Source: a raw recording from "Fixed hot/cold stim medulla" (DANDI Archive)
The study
Live larval zebrafish are imaged by two-photon microscopy while the water flowing past them is warmed and cooled, to ask how neurons of the medulla represent hot and cold. Optical planes through the hindbrain are recorded one after another, each during its own run of the same temperature sequence.

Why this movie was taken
It is one plane (index 15) of the series from fish 95, 6 days post fertilisation, nac -/-; Elavl3-H2B:GCaMP6s. The plane is aimed at the medulla, but neighbouring regions may be included. The indicator is in neuronal nuclei: each small spot is a nucleus, brighter when its neuron is active. One grey panel, 0-1068 s, 171 frames, each a 6.3 s average of 15 raw frames, so faster events are blurred; 0.893 µm pixels. Temperature (approximate): near 24.6 °C until 32 s; 19.2 at 80 s; 24.7 at 107 s; 29.9 at 164 s; 33.2 at 220 s; slow drift to 31.3 at 325 s; 19.0 at 419 s, held to 501 s; near 25 at 548-628 s; near 31.9 at 662-733 s; 25.5 at 814 s; 18.6 at 927 s, held to 971 s; 28.4 at 1010 s; 25.2 at 1052 s; 28.6 at the end. Smoothed, fixed contrast, no motion or bleaching correction; speckle is photon noise and focus can drift. Orientation may be rotated or mirrored.

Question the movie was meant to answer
Does nuclear fluorescence in this plane change with water temperature, and if so, where and when?

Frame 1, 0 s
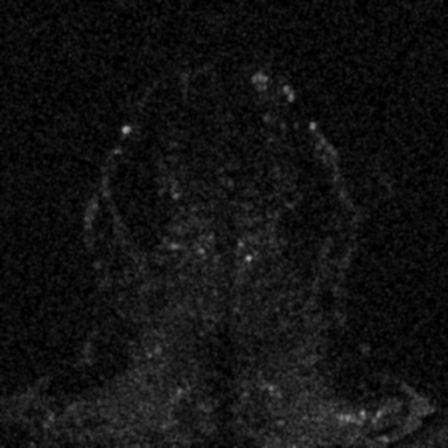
The filmed tissue is the brain of a 6-day-old zebrafish, in a plane aimed at the medulla, the hindbrain region that receives sensory input from the head and drives motor circuits. The tissue tapers toward one end, probably the tail side, where the medulla narrows into the spinal cord; the broad end is probably the front of the hindbrain. In other work on larvae, sensory neurons including those of the trigeminal ganglion respond to heat [PMC10071644], in part through TRP channels, and pass temperature signals to hindbrain neurons. Some of these follow warmth or cold itself, others its rate of change, and the combined signal helps set swimming.

Here neurons carry GCaMP6s tethered to histone H2B. Spiking lets calcium enter the cell and spread to the nucleus, so nuclear fluorescence reports activity slowly, over seconds. The experiment will cool and warm the water repeatedly; a temperature-coding neuron should respond the same way each time.

At about 24.6 °C, before the first cooling, most neurons give little signal. A faint, roughly paired mass of tissue flanks a dark midline, and only scattered nuclei stand out, several beside the midline. These may be spontaneously active or may simply hold more indicator; one frame cannot tell. The outer rim of the head is probably mostly skin or other non-neural tissue, perhaps autofluorescent, although beaded spots in the loop on each side could be neurons of cranial ganglia. The rim is therefore poor evidence of brain activity.

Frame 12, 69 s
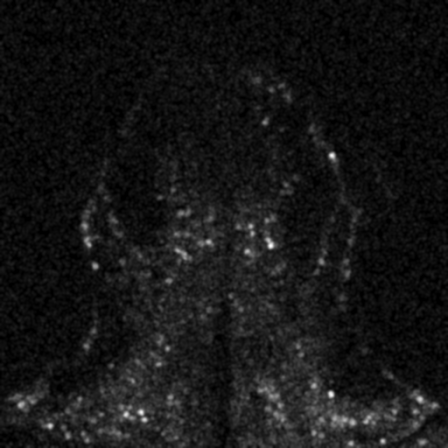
Neurons on both sides of the midline become more active as the water cools from about 24.6 to 20 °C, suggesting a cold-driven population. The paired clusters beside the midline brighten only weakly before cooling begins at 32 s, then several nuclei strengthen through 69 s. Many more light up across the broad end of the tissue, which may include regions next to the medulla. A gradual build-up fits neurons that follow cold itself or accumulate its input, smoothed by slow nuclear calcium.

Two neighbouring nuclei in the broad end behave differently: they flare at 38-44 s, just after cooling starts, and are dim by 57 s. They may signal the onset of cooling, or a swim bout or spontaneous activity.

Part of the gain is probably focus: non-neural rim tissue also changes, and the bright midline nuclei of 0 s are lost by 13 s, before any cooling. Rewarming will test whether the rise is temperature-driven.

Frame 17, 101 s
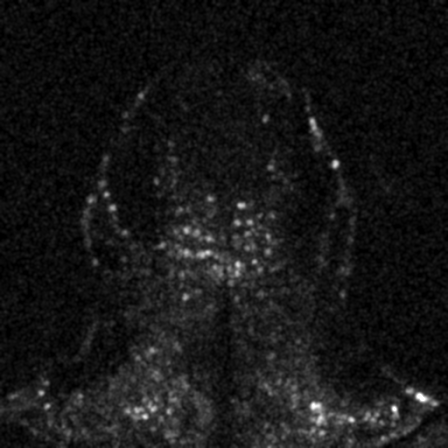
Rewarming, which starts near 80 s, coincides with a change in which neurons shine, but part of that change is probably the tissue moving through focus. While the water is coldest (75-82 s), the paired midline clusters and the groups in the broad end hold their signal, as cold-following neurons would. At 88 s many nuclei dim together. By 94-101 s, at roughly 22-24 °C, a fuller set of nuclei appears in the paired clusters, along with a new band bridging the midline on their broad-end side. Meanwhile, an elongated group beside the midline in the broad end and a row along its flank fade; one flank nucleus that peaked at 82 s is lost between 88 and 101 s.

The fading is what loss of cold drive would give, and the new band could be neurons excited by warming. However, the non-neural rim changes its pattern in the same frames, so different nuclei may simply have entered the plane. This first rewarming is therefore not the clean test hoped for; the same nuclei must respond again in later cycles.

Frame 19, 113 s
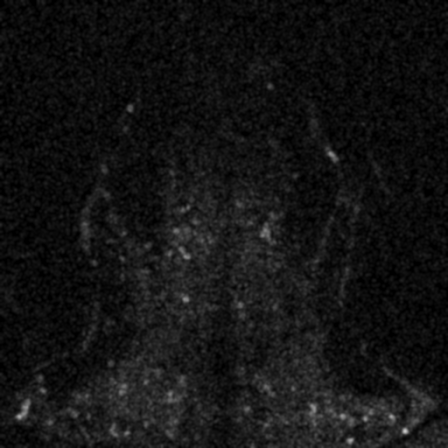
The active nuclei of the paired midline clusters largely disappear as rewarming ends and the water settles near 24.7 °C, but this probably reflects tissue movement more than neurons falling silent together. The band bridging the midline is nearly gone by 107 s, and by 113 s the clusters hold only a few blurred nuclei that do not match those of 101 s. The groups in the broad end also dim, and the non-neural rim changes in the same frames, which loss of neural drive would not explain. Nuclear GCaMP6s typically decays over several seconds, so some real fading could be mixed in.

The band's loss weakens my suggestion that it is excited by warmth itself, because the water stays as warm as it was when warming stopped. Neurons tuned to warming rate fit better, since warming ends at about 107 s, just as the band goes. One nucleus on the broad-end side of the clusters stays visible throughout, so not every cell has left the plane. Its slow weakening gives little sign of temperature tuning here.

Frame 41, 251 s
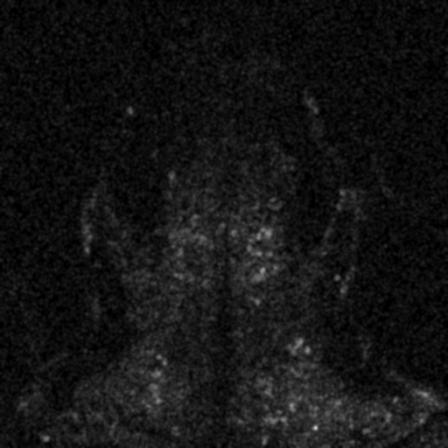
Warming from about 25 to 33 °C, interrupted by slight cooling from 164 to 197 s, does not recruit neurons steadily; lasting activity becomes prominent only from about 245-251 s, after the water has peaked and begun its slow drift down. The paired midline clusters still hold distinct nuclei at 138 and 151 s, then fade, and at 182 s, near 29 °C, few stand out. A simple heat-following population would have kept brightening.

Twice, at 126 s in steady neutral water and at 214 s during warming, nuclei on both sides of the clusters and broad end brighten together for about one 6 s average. The non-neural rim gains too, so a swim bout, which would both drive motor circuits and move the tissue, is a likely guess.

By 251 s several nuclei in the clusters are bright, mainly on one side of the midline, and groups in the broad end light up on both sides. Some of these groups appear at 207-214 s, vanish at 226 s near peak heat and return. The gain could be a slow response to sustained heat, but a swim or a small focus shift could also explain it.

The nucleus I called visible throughout at 113 s is faint at 138 s and gone by 157 s, so it is no stable reference.

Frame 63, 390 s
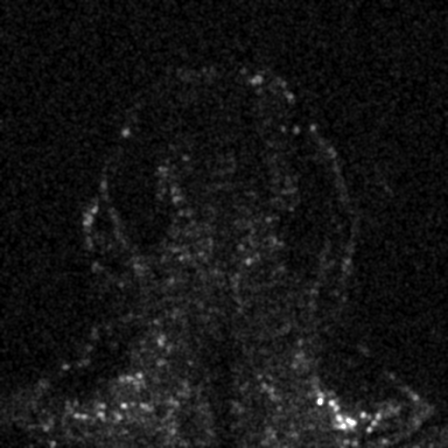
Cooling from about 31 to 23 °C coincides with a strong signal in neurons at the outer edge of the broad end, but the paired midline clusters lose theirs. The edge nuclei are already visible at 276 s in warm water, so they are not silent in heat. By 390 s one group is far brighter than its counterpart across the midline, which could be cold drive, activity around a swim, or nuclei entering focus.

Before cooling, at 258-264 s, the groups I noted at 251 s strengthen on both sides, including a column in the broad end. The cluster nuclei fade by 276 s, still near 32 °C, which weakens my suggestion of a sustained heat response there, although parts of the column remain.

The clusters light up again on both sides at 320 s. A neighbouring pair of nuclei stays bright to 352 s, weakens by 364 s and is lost by 377 s. Taken alone, this argues against the cold-following I proposed for these clusters. However, the non-neural rim closes around the narrow, probably tail-side, end over the same period, so the plane probably shifted as the water cooled. The coming cold hold can test whether the edge group stays active.

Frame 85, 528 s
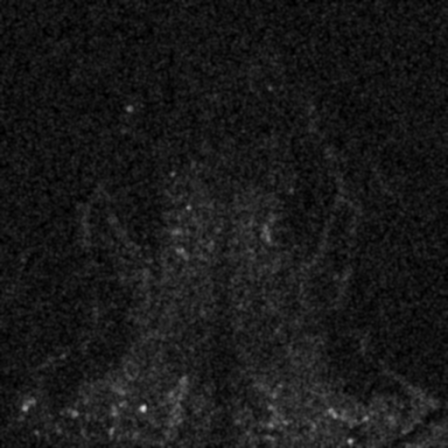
The cold drive seems to split the neurons into transient and sustained groups, but tissue movement may create much of that split. As the water reaches 19 °C (415-433 s), nuclei light up on both sides of the broad end and in the paired midline clusters, and a row along the flank brightens where one did near 19-20 °C in the first cooling. During the steady cold, many broad-end nuclei fade from about 446-459 s, including much of the outer edge group, as neurons that adapt or signal cooling would. However, the non-neural rim opens again at the narrow end while the temperature is constant, so the plane itself relaxes during the hold.

One broad-end nucleus is the better candidate for following cold: it brightens after 390 s and stays at the top of the recorded range to 521 s, past the start of rewarming. The midline clusters also keep active nuclei on both sides to 503 s, though not all the same ones, so their loss at 390 s no longer argues strongly against cold-following.

By 528 s, near 22 °C, nearly all nuclei dim, even the persistent one, which is still visible. The rim dims too, so movement or focus loss probably adds to any fall in cold drive. The even lift across the field at 509 s, which includes empty background, is instrumental.

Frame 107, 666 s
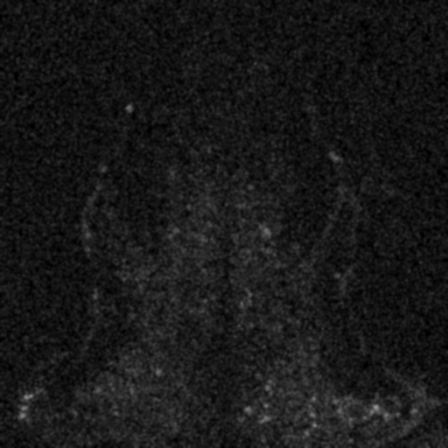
Return to neutral water is compatible with the cold-following idea, but its clearest event is a brief burst. The broad-end nucleus that stayed bright through the cold hold is lost by 547 s, near 25 °C, and does not return. At 622 s the midline clusters again show the elongated pair of signals seen at 528 s, one on each side, so the plane has probably come back to a similar depth. The nucleus is still missing then, which favours loss of cold drive over simple defocus, although local tilt remains possible.

At 559 s, in steady neutral water, nuclei of the clusters, a row bridging the midline and columns in both sides of the broad end flash together, and most are dim again by 565 s. The non-neural rim also gains, so a swim that recruits these neurons and jolts the tissue is likely. One broad-end nucleus, already bright at 547-553 s, and neighbours that join at 559-565 s outlast the flash, then weaken by 597 s and are gone by 622 s.

Warming to about 32 °C again recruits no lasting heat population. A ring of cluster nuclei appears at 641 s, a weaker bilateral flash follows at 647 s, and both are lost by 666 s, while several broad-end nuclei on one side brighten modestly. One member of the elongated pair is probably visible in cool, neutral and hot water, arguing against strong temperature tuning there.

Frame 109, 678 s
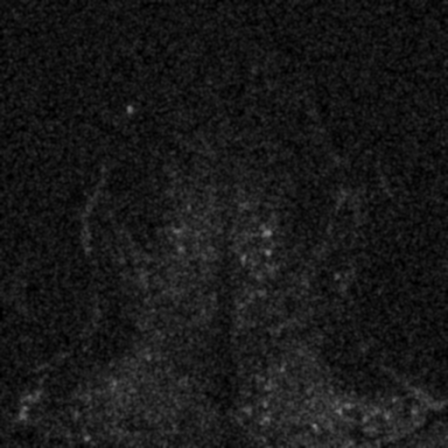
Steady hot water, near 31.9 °C, does not hold these neurons in a fixed pattern of activity. The broad-end nuclei that brightened on one side at 666 s are already weaker or replaced by a different bright group at 672 s, and that group dims by 678 s. The modest gain I noted there was therefore not a sustained heat response.

Over the same 12 s, the midline clusters regain a few distinct nuclei. One cluster nucleus, probably the persistent member of the elongated pair, stays visible throughout. A neighbour on its broad-end side and another closer to the midline sharpen by 678 s, with fainter nuclei opposite. Slow nuclear calcium following the recent warming could contribute, as could spontaneous or swim-related activity. However, one bright patch of the non-neural rim fades while a thin strand appears farther out, so a small focus shift probably explains part of the exchange.

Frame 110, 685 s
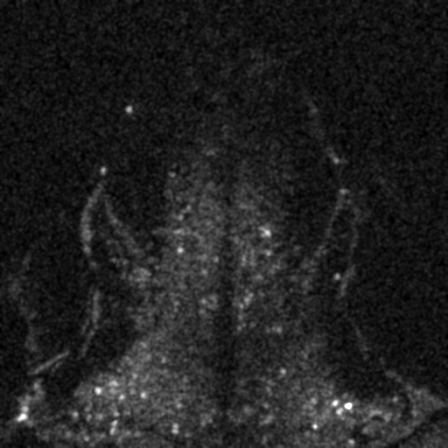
The whole head brightens together within about 6 s while the water holds steady near 32 °C, so this is not a brain-wide response to heat. Above background, the signal rises about three- to fourfold in the broad end on one side of the midline but only about twofold on the other. The non-neural strands along the rim gain as well, and empty background does not. Excitation or light collection has therefore probably recovered, unevenly, with little sideways movement of the tissue. Brightness before and after this moment, and on the two sides, can no longer be compared directly.

Some neurons depart from this shared gain. In the broad end, a few nuclei on each side now stand well above their surroundings, including one in a tight group that was only faint at 678 s. These could be active neurons, perhaps around a swim, or nuclei brought into focus. In the midline clusters, the persistent nucleus roughly doubles, no more than the tissue around it, so it gives no sign of a change in its own activity. The neighbour on its broad-end side gains less than its surroundings, suggesting falling calcium or a slightly different depth.

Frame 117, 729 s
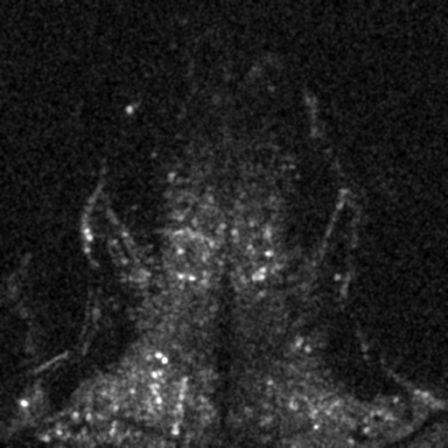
Prolonged, steady heat near 32 °C now coincides with a new set of bright neurons, but a slow change of depth explains much of the turnover. The uneven brightness gained at 685 s persists. Little else changes until 697 s. By 704 s the short column of nuclei beside the midline, on the broad-end side of the clusters, has faded, and two or three isolated broad-end nuclei stand out. From 710-716 s, a row of nuclei and an elongated group beside it build up on one side of the broad end. By 729 s, nuclei on both sides of the midline clusters are bright too.

A delayed response to sustained heat, or circuits active around swimming, could produce this gradual gain. The row closely resembles the broad-end column seen from about 251 to 320 s, which also emerged tens of seconds after the water had become hot. That repeat keeps a slow heat response possible. However, one spot on the non-neural rim disappears while others sharpen, which favours movement through focus, and the tissue may pass through the same depth late in each warm period. One cluster nucleus stays visible throughout, so some cells remain in the plane.

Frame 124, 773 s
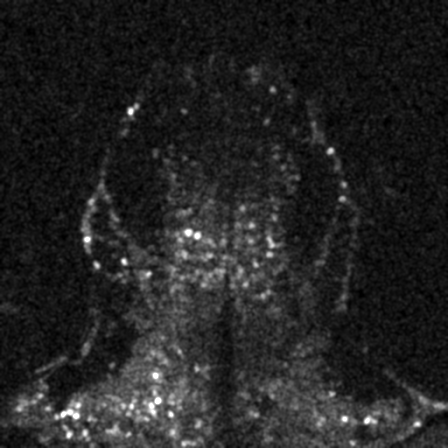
Cooling from about 32 to 29 °C, starting near 733 s, is again accompanied by signal in the outer edge group of the broad end. These nuclei strengthen at 741 s, are bright by 754 s and stay so. An edge group also brightened during the 390 s cooling, so the repeat is compatible with neurons driven by falling temperature; at about 29-30 °C the water is still warm, which fits the direction of change better than cold itself. The stronger side is now the opposite one from 390 s, but that side gained most in the uneven brightening at 685 s, so the imbalance says little about the neurons.

At 748 s, nuclei of both clusters and of the broad end flash together for about one 6 s average, with a smaller gain in the non-neural rim, as around a swim. In the clusters, the pair nearest the broad end is lost by about 773 s, and a pair nearer the narrow end on the same side is bright from 748 to 773 s, at the same place as the pair noted at 346 s.

However, the non-neural rim again closes around the narrow end, as it did at 390 s. Cooling may therefore shift the tissue reproducibly, so repetition alone cannot prove tuning. Two row nuclei persist as their neighbours vanish, which could reflect tilt or separate activity.

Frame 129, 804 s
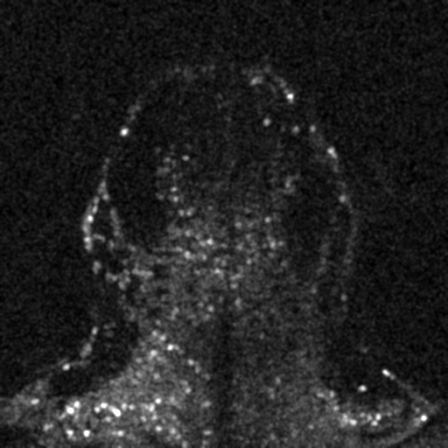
Cooling from about 29 to 26 °C replaces one set of visible neurons with another, and the sequence resembles the earlier cooling. In the midline clusters, the pair nearer the narrow end is bright through 785 s, weakens from 792 s and is lost by 804-811 s. It sits where the pair of 346 s did, and it fades over similar temperatures. That repeat fits neurons losing warm drive, but the non-neural rim also passes through the same pattern on both occasions, so tissue that moves the same way each time the water cools explains it at least as well.

Movement probably contributes much of it. The rim fills in around the narrow end over the same frames, and an isolated broad-end nucleus dims in step with the pair. By 804 s, new nuclei stand out farther toward the narrow end on that side.

Outer edge nuclei remain bright on both sides throughout, although individual members change and the row inward from them strengthens to 798 s. Their persistence is compatible with drive by falling temperature; the coming cold hold can test whether it outlasts the cooling.

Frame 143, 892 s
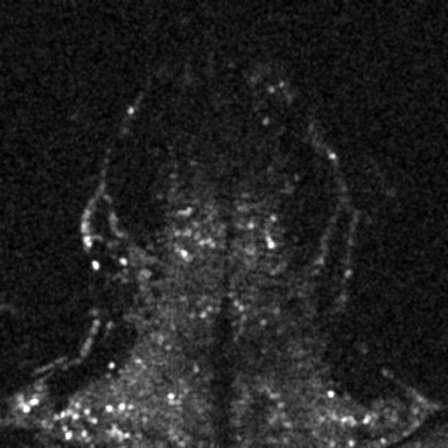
As cooling resumes after a pause, the midline clusters regain active neurons on both sides, as they did near 19 °C in the earlier cooling. The water only drifts from about 25.5 to 24 °C between 814 and 872 s, then falls to about 22 °C by 892 s. A few cluster nuclei build up from 861 s and are strong by 880-892 s, including an elongated signal on each side. If these are the pair seen at 528 and 622 s, their gain as cooling resumes suggests cold or cooling may modulate them after all, against my 666 s reading.

In the broad end, the inward row behaves differently: much of it weakens by 836 s and it is largely gone by 848-861 s, soon after rapid cooling stops. Drive by falling temperature would end then, so the row fits a cooling-rate signal. A single nucleus near the midline brightens by 823 s, peaks at 829-836 s and fades over the next 20-40 s, probably spontaneous or swim-related activity, or a nucleus passing through the plane.

However, during the same pause the non-neural rim fades at the narrow end, and isolated spots along one flank brighten by 880 s. The plane therefore probably relaxed as cooling stopped, which would imitate a rate signal.

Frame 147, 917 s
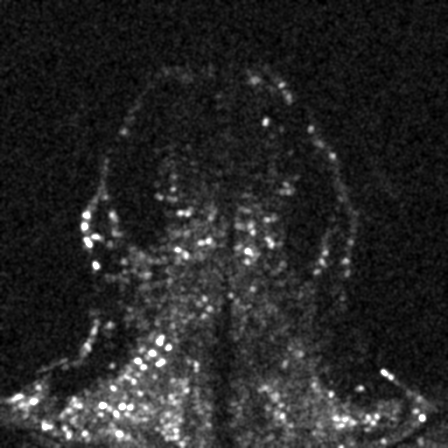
A compact group of neurons along one flank of the broad end becomes strongly active as the water nears its coldest point, cooling from about 22 to 20 °C. About eight nuclei, barely visible at 892 s, emerge by 905 s and brighten in place through 917 s. Nuclei on this flank lit up in a similar arrangement at 75-88 s and around 400-434 s, also near 19-21 °C, so the same population has now probably responded in all three coolings. The gradual rise fits cold drive that recruits cells late, with nuclear calcium building over seconds. The opposite flank also roughly doubles, from the lower level left by the uneven brightening at 685 s, so the response is probably bilateral.

In the midline clusters, a nucleus near the midline on the other side strengthens from 898 s. The elongated signals do not keep rising: one resolves into two neighbouring nuclei and the other weakens slightly, so my 892 s case for cold modulation of that pair is weaker, although the clusters as a whole gain.

Movement probably contributes, because non-neural rim spots sharpen and an isolated spot beside the flank fades. However, several broad-end nuclei hold their positions and brightness, making a shift alone less likely. The cold hold and rewarming will test whether the flank group follows temperature.

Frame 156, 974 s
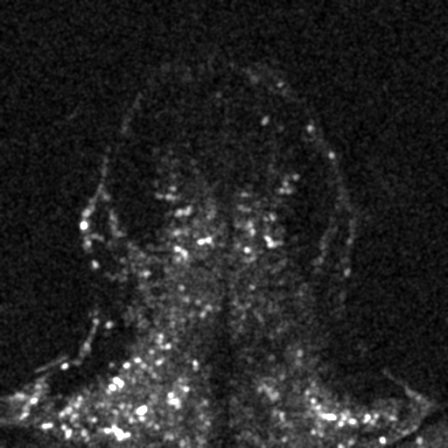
The steady cold now sustains most of the activity it recruited. The compact flank group stays bright as the water reaches about 18.5 °C and, as a group, through 967 s, although some members weaken from 942 s while others hold, and its strongest nuclei begin to fall only at 967-974 s, about when rewarming starts. The flank across the midline holds too. The brightest nuclei reach the top of the recorded range, which hides modest changes. This fits neurons that follow cold, with at most partial adaptation. The non-neural rim changes less here than in the earlier hold, so the fading I saw from 459 s may have been largely movement.

Just beyond the flank group, a tight pair or trio brightens around 955 s and stays bright, while the outer edge group on the opposite side also strengthens. In the midline clusters, the elongated signals hold or gain through 974 s, and both clusters keep the arrangement they had at 917 s, partly restoring the case for cold modulation there.

The rim does dim at the narrow end and along both sides late in the hold, so slow movement through focus probably contributes to the exchange of individual nuclei. Rewarming has only just begun, so it tests nothing yet.

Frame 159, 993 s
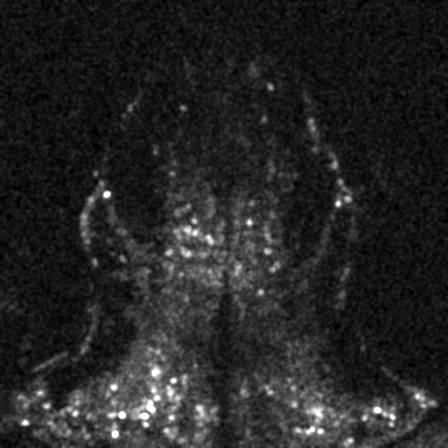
Fast rewarming, from about 18.6 to 23 °C, ends the cold-hold pattern, and a different set of neurons becomes visible. In the broad end, the string of nuclei along one flank fades from 974 s and is lost by 986 s, after about 2 °C of warming. The midline-cluster signals weaken through 980-986 s. Falling cold drive could contribute, since this loss spreads over about 12 s and nuclear GCaMP6s could follow much of it, and the flank nuclei also went out at the start of the first rewarming. However, nearby non-neural spots vanish with them, so movement is probably mixed in. One large broad-end nucleus brightens from 980 s and stays bright, so not every neuron follows.

By 993 s the clusters show more separate nuclei, mainly on one side, with a diffuse band bridging the midline on their broad-end side. This resembles 94-101 s, at similar temperature and warming rate. The repeat partly revives the warming-excited idea I weakened at 113 s, possibly as rate coding. However, rim spots sharpen together, so rapid warming may simply move the tissue the same way each time.

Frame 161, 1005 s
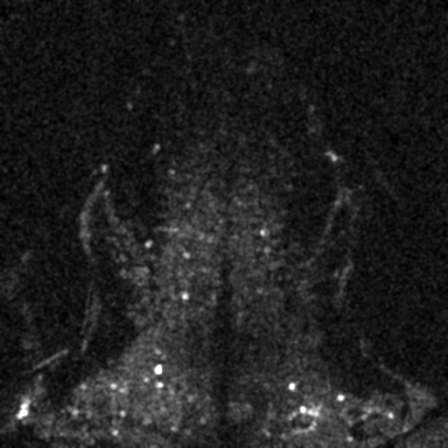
The rapid warming continues from about 23 to 27 °C, but the newly visible midline-cluster neurons do not stay bright with it. At 999 s the band on the broad-end side of the clusters resolves into short rows of separate nuclei, mostly on one side; by 1005 s the rows are gone, leaving diffuse tissue and a few spots. Because warming has not yet slowed, this weakens the rate coding I suggested at 993 s.

Movement is the better explanation. The rim at the narrow end fades in the same 6 s while other rim spots appear, and the loss repeats the one near 24.7 °C in the first rewarming. At 999 s, near 25 °C, the broad end also shows a column resembling the one that built up in hot water by 729 s, so that column does not require heat.

A few cells stand apart. The large broad-end nucleus stays bright throughout, as two neighbours toward the narrow end sharpen at 999 s and then fade. One nucleus on the broad-end side of the clusters and another in the opposite broad end, both faint at 993 s, brighten nearly in place. They could be warming-driven, but may simply be entering focus; the coming cooling can test them.

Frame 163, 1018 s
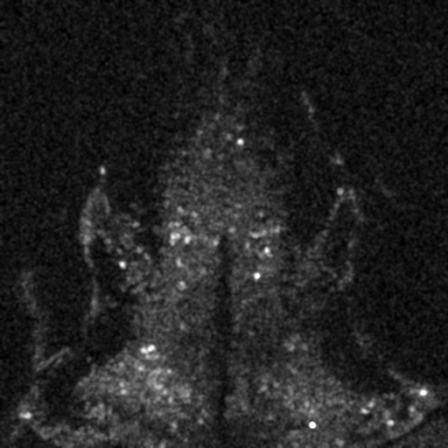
Warming levels off near 28.4 °C from about 1010 s, while the visible neurons change faster than temperature tuning easily explains. In the broad end, the large nucleus that stayed bright through rewarming weakens by 1011 s. Its close neighbour holds until then, and both are lost by 1018 s, when a pair toward the narrow end shines. The opposite nucleus I proposed as warming-driven is also faint by 1011 s, with the water still at its warmest. Its loss as warming stops fits warming-rate drive, but a depth change fits at least as well.

The midline clusters stay mostly diffuse at 1011 s, then show many nuclei on both sides by 1018 s, with the temperature unchanged. Release from warming or swim-related activity could contribute. However, brain tissue now reaches farther into the narrow, probably tail-side, end and the non-neural rim changes, so the plane probably cuts a different depth and brings many of these cells into view. One nucleus on the broad-end side of the clusters and one in the broad end brighten or stay bright in place from 1011 s, making them better candidates for real activity.

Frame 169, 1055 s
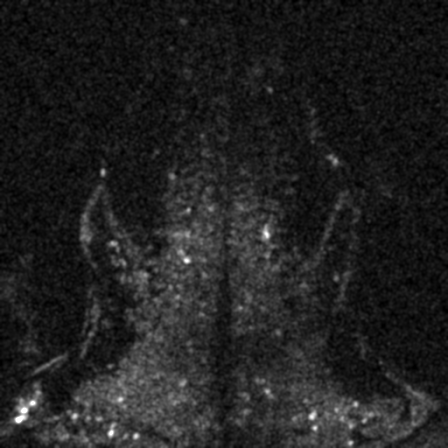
Gentle cooling from about 28 to 25 °C, which starts near 1023 s, does not steadily silence or recruit one population; the visible neurons turn over in steps. At 1030 s the midline clusters and both sides of the broad end peak together for about one 6 s average, and the non-neural rim gains with them, as in the earlier bursts that may accompany swims. The nuclei on one side of the clusters, including the one I favoured at 1018 s, are nearly all gone by 1037 s. A pair on the other side is brightest at 1037-1043 s and then fades. This exchange within 6 s is faster than nuclear GCaMP6s usually clears, and rim spots at the broad end weaken with it, so tilt or movement through focus probably dominates.

The broad-end nucleus noted at 1018 s stays bright in place to 1049 s across most of the cooling, which gives no sign of strong temperature tuning. Other broad-end nuclei shine at 1037-1043 s, but by 1055 s, when rewarming has just begun, signal is mostly confined to the outer edge on both sides. That partly recalls earlier coolings, though these cells are weaker. Brain tissue withdraws from the narrow end and rim spots brighten on one flank, so depth has changed again.

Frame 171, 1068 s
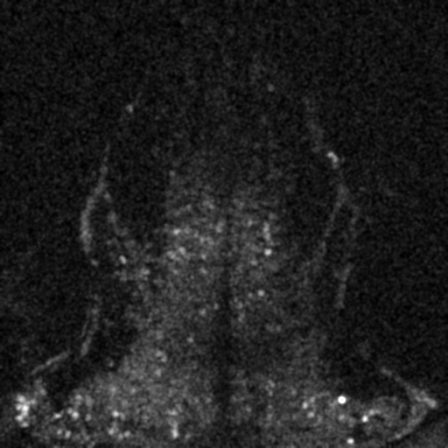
Rewarming from about 25 to 28.6 °C again exchanges the visible neurons rather than recruiting a clear warm population. In the midline clusters, the brightest nucleus on each side weakens by 1062-1068 s. By 1068 s a nucleus on the broad-end side of one of them has taken over, while several weaker nuclei emerge on the opposite side. In the broad end, one nucleus flares by 1068 s after being inconspicuous at 1062 s. It could signal warming onset or a swim, but the recording ends before that can be tested. Outer edge nuclei remain on both sides during warming, which weakens the link with cooling I drew at 1055 s.

The non-neural rim extends farther around the narrow end on one side as a new spot appears, so movement probably contributes.

Overall, nuclear fluorescence changes repeatedly alongside temperature. The best candidates are cold-responsive: the midline clusters and broad-end flank neurons brightened in all three cold periods. Shifting tissue still clouds the tuning of single cells, and no neuron here shows a reliable heat response.

